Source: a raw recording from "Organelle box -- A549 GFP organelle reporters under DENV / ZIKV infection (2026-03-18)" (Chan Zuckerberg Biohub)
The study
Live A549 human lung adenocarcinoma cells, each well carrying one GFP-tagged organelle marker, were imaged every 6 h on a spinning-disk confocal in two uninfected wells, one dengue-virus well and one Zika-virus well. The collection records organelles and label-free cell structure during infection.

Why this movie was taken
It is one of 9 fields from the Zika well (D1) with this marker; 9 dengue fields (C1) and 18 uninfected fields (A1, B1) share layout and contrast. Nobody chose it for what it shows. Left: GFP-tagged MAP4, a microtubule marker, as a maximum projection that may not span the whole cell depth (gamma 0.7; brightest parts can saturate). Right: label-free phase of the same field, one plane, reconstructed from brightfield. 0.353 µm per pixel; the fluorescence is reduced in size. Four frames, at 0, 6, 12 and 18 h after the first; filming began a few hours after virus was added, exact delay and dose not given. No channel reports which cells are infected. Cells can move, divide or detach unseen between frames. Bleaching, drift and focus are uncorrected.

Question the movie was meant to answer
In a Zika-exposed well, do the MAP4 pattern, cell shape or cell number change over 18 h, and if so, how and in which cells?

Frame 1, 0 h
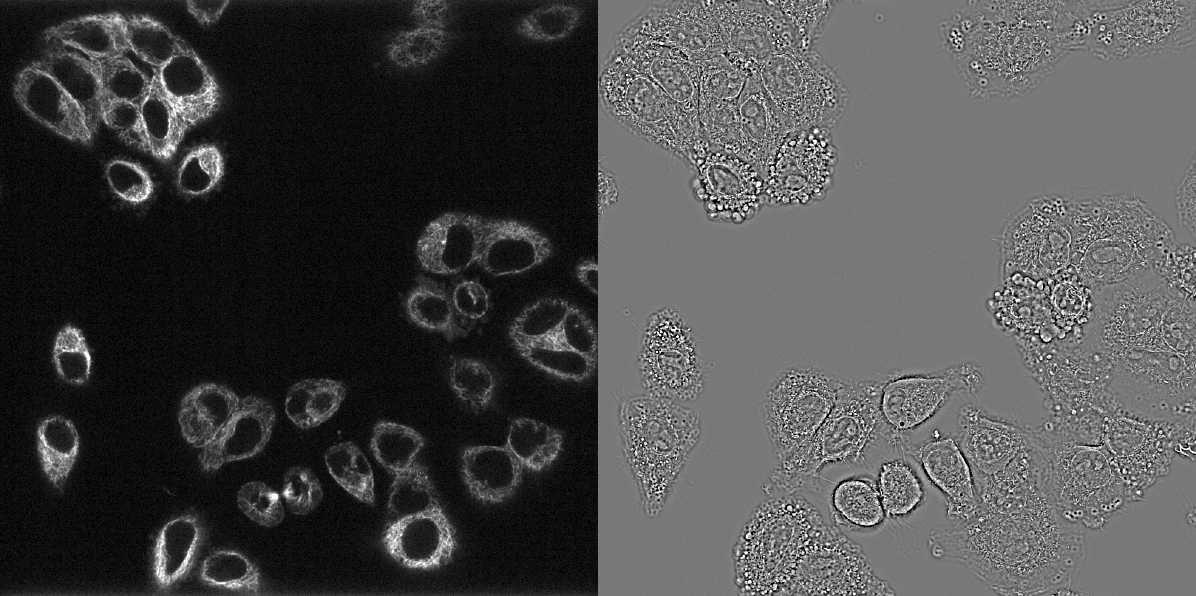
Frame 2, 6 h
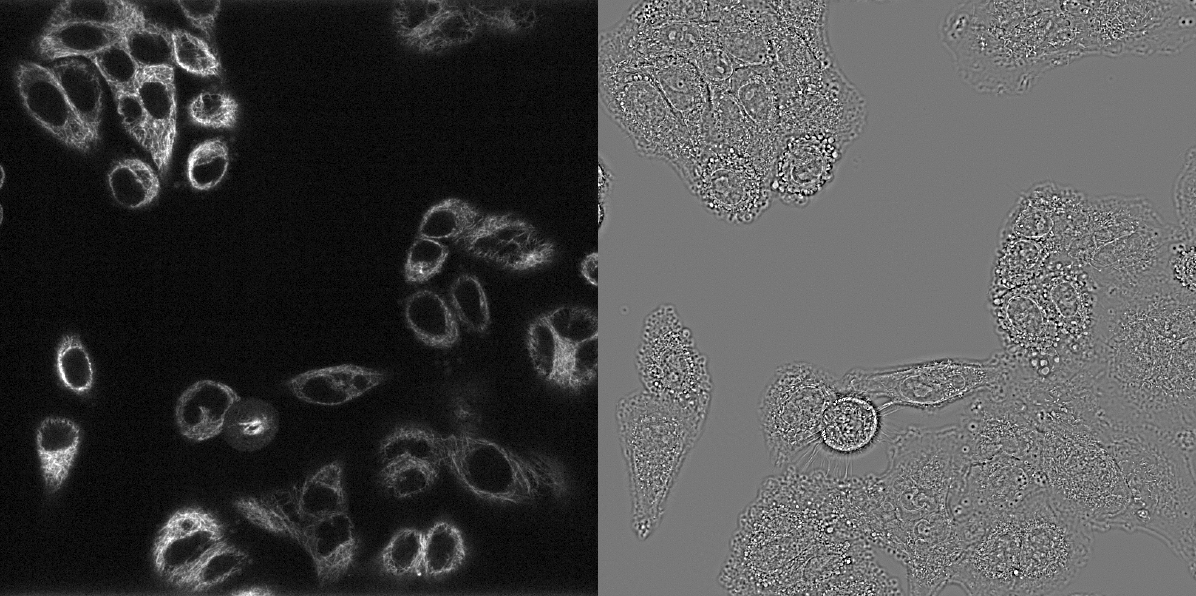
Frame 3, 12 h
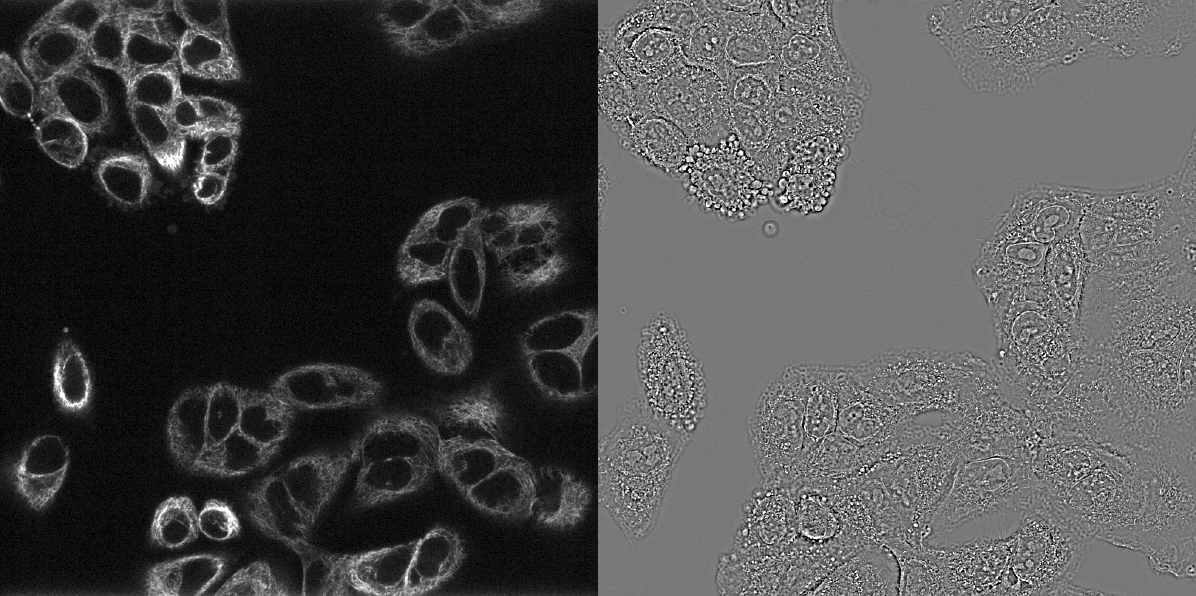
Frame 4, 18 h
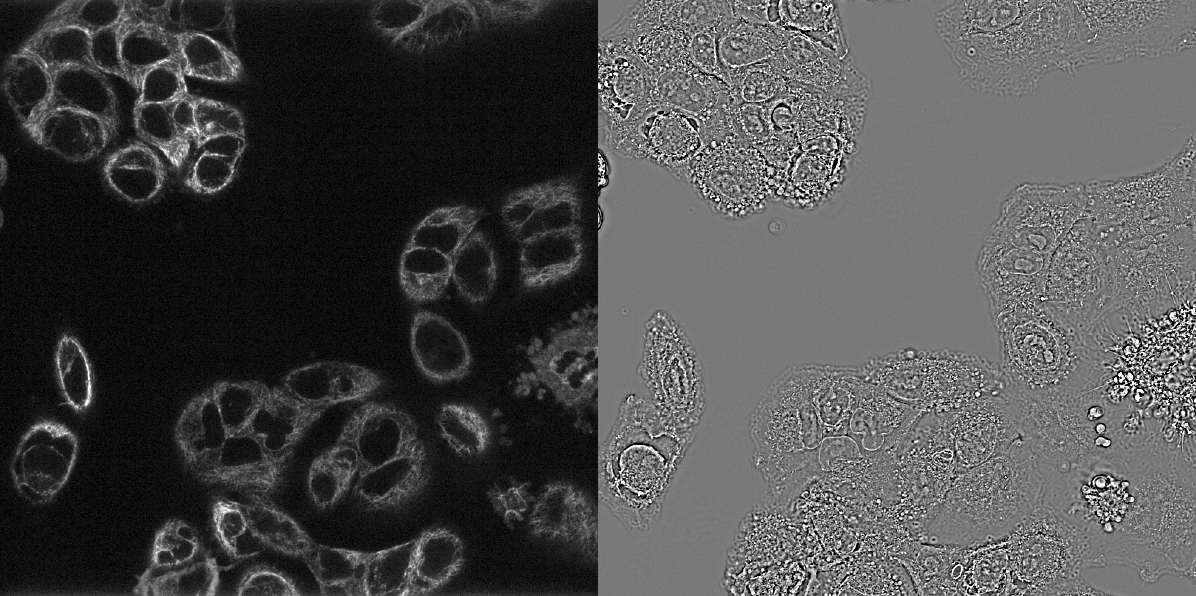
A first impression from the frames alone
Perinuclear clear gaps appear late, with MAP4 pushed into thin shells and walls. At 18 h several cells show phase-clear rings or crescents around or beside the nucleus, and MAP4 forms a thin outer shell where earlier frames had a graded mesh. Flat neighbours keep an ordinary mesh, so this is not a field-wide focus change. According to the notes, it recurs in a second Zika field and was not seen in the uninfected fields checked. ER-derived vacuolation or a compartment bounded by microtubules could each explain it. There is one Zika well and no infection marker, so a viral cause is inferred.

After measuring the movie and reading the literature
Some Zika-well cells develop clear gaps late
By 18 h of filming, about five cells in one Zika-well field and at least four in another held clear pockets beside or around a round central body, with microtubules in thin walls, while none was seen in one dengue and two uninfected fields; this resembles swelling and microtubule caging already described for Zika virus.

No infection stain, organelle marker, replicate Zika well or blind score is available, so cause and identity are untested. What follows is a contrast between fields.

The gaps are real, but in some cells only. By eye, and not blind, five cells of the main movie and at least four of ZIKV_4 have clear-edged gaps at 18 h; none was seen in one dengue and two uninfected fields. The best case is the lower-left cell. At 12 h it has an ordinary nucleus and graded mesh; at 18 h a smooth crescent surrounds a granular disc, with MAP4 as an outer shell and faint inner rim, and its low-MAP4 fraction goes from 0.18 to 0.50. Its upper neighbour already had its hole at 6 h, so the late-shell claim holds clearly for one of the two.

Two measures compare fields. An automatic count of MAP4 holes, nuclei included, with bold phase rims gives 28 of 86 in Zika, 5 of 59 in dengue and 1 of 56 in uninfected fields at 18 h. It rises from 1/24 to 15/46 in ZIKV_4, but only from 8/37 to 13/40 in the main movie, which speaks against a clean late onset there. Hand-masked ridge length gives 12.7 and 9.0 against 2.69, 1.22 and 1.21; it also picks up cell borders and blebs. ZIKV_0 lost focus. Both usable Zika fields come from one well.

Could the data format make this? The MAP4 projection may not span the cell, and phase is one plane, so a hole need not be empty through the whole depth. Coincidence of MAP4 holes and phase edges, beside normal neighbours in the same frame, makes a pure artefact unlikely.

I infer giant vacuoles, plus in a few cells a replication compartment bounded by microtubules; one ZIKV_4 cell shows MAP4-dark hole, granular body and lumen apart. Methuosis-like vacuoles, clefts between cells and stress in this well remain open.

Both parts are in print. The nearest paper opened, PMC13288479, describes a microtubule cage around replication vesicles and nucleus in Zika-infected A549 cells. PMC8699624 shows microtubules in and around the Zika viroplasm. ER-derived vacuoles are credited to Monel et al. 2017, which could not be opened. New is at most the joint view in live unstained cells, clear in two. The record reports no phenotype. Blind scoring of all 36 fields, replicate wells, and ER and double-stranded RNA staining would settle it.

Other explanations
1. Endolysosomal or macropinocytic vacuoles (methuosis-like), with or without virus. For: large smooth lumens. Against: nothing here separates them from ER; about 0.25 as their origin.
2. Stress or dying cells particular to this well. For: one Zika well, with debris at 18 h in both fields. Against: not seen in the other three wells, one or two fields each (1 dengue, 2 uninfected). About 0.15.
3. Clefts between or over neighbouring cells in thick islands. For: some ridges follow cell borders; dark junction lines occur in uninfected islands. Against: a near-closed crescent in the lower-left cell, lying inside its MAP4 shell. Explains some; about 0.07 as main cause.
4. Focus, display or projection. For: phase is one plane, and the MAP4 projection may miss depth, so a MAP4 hole need not be empty through the cell. Against: holes coincide with phase edges, contrast is fixed, saturation at most 0.0009 in the main movie, neighbours are sharp. About 0.03.
5. Rounding or division. For: round cells raise the score at 0 h in the main movie. Against: the nine gap cells are attached and without spindles.

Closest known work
Nearest opened: PMC13288479 (passages): Zika and West Nile in A549; asymmetric replication vesicles and nucleus surrounded by a microtubule cage, in about 80% of Zika-infected control-siRNA cells. Same cell line and virus; differs in fixed staining, and no vacuole passage was returned.
PMC8699624 (opened, passages): Zika in SNB19 cells; toroidal ER viroplasm with microtubules at its core and around it, mature viroplasm in 79% of infected cells at 24 h; dengue 2 forms similar toroids, apparently slower. Differs: cell line; giant clear lumens not met in the passages read.
PMC6971992 (opened, review): credits Monel et al. 2017 with time-lapse and electron microscopy of extensive ER-derived vacuoles and paraptosis-like death. Same: large vacuoles in Zika-infected cells. Differs: no MAP4 described.
PMC9555206 (opened, passages): 88% (217 of 247) of Zika-infected neural progenitors vacuole-positive.
PMC5470047 (Monel 2017) and PMC5340982 (recalled cytoskeleton paper): not in the open collection, not read.
PMC10754076 (search result only): live imaging of flavivirus ER compartments, said to form independently of microtubules.
Left as new: only the view of gap and MAP4 walls together in live, unstained A549 cells.

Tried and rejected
Dark-area detector: missed visible gaps and scored high in the defocused ZIKV_0 movie. Unmasked ridge density: inflated by debris and round cells, repeated with hand masks. Hole-rim count: kept as a contrast between fields, rejected as a vacuole count because nuclei and debris are included. ZIKV_0 rejected after frame 1 for focus. Upper-left cell rejected as a case of late gap formation. Not opened (five-movie limit): ZIKV_3, DENV_1, uninfected1_1, uninfected2_8.

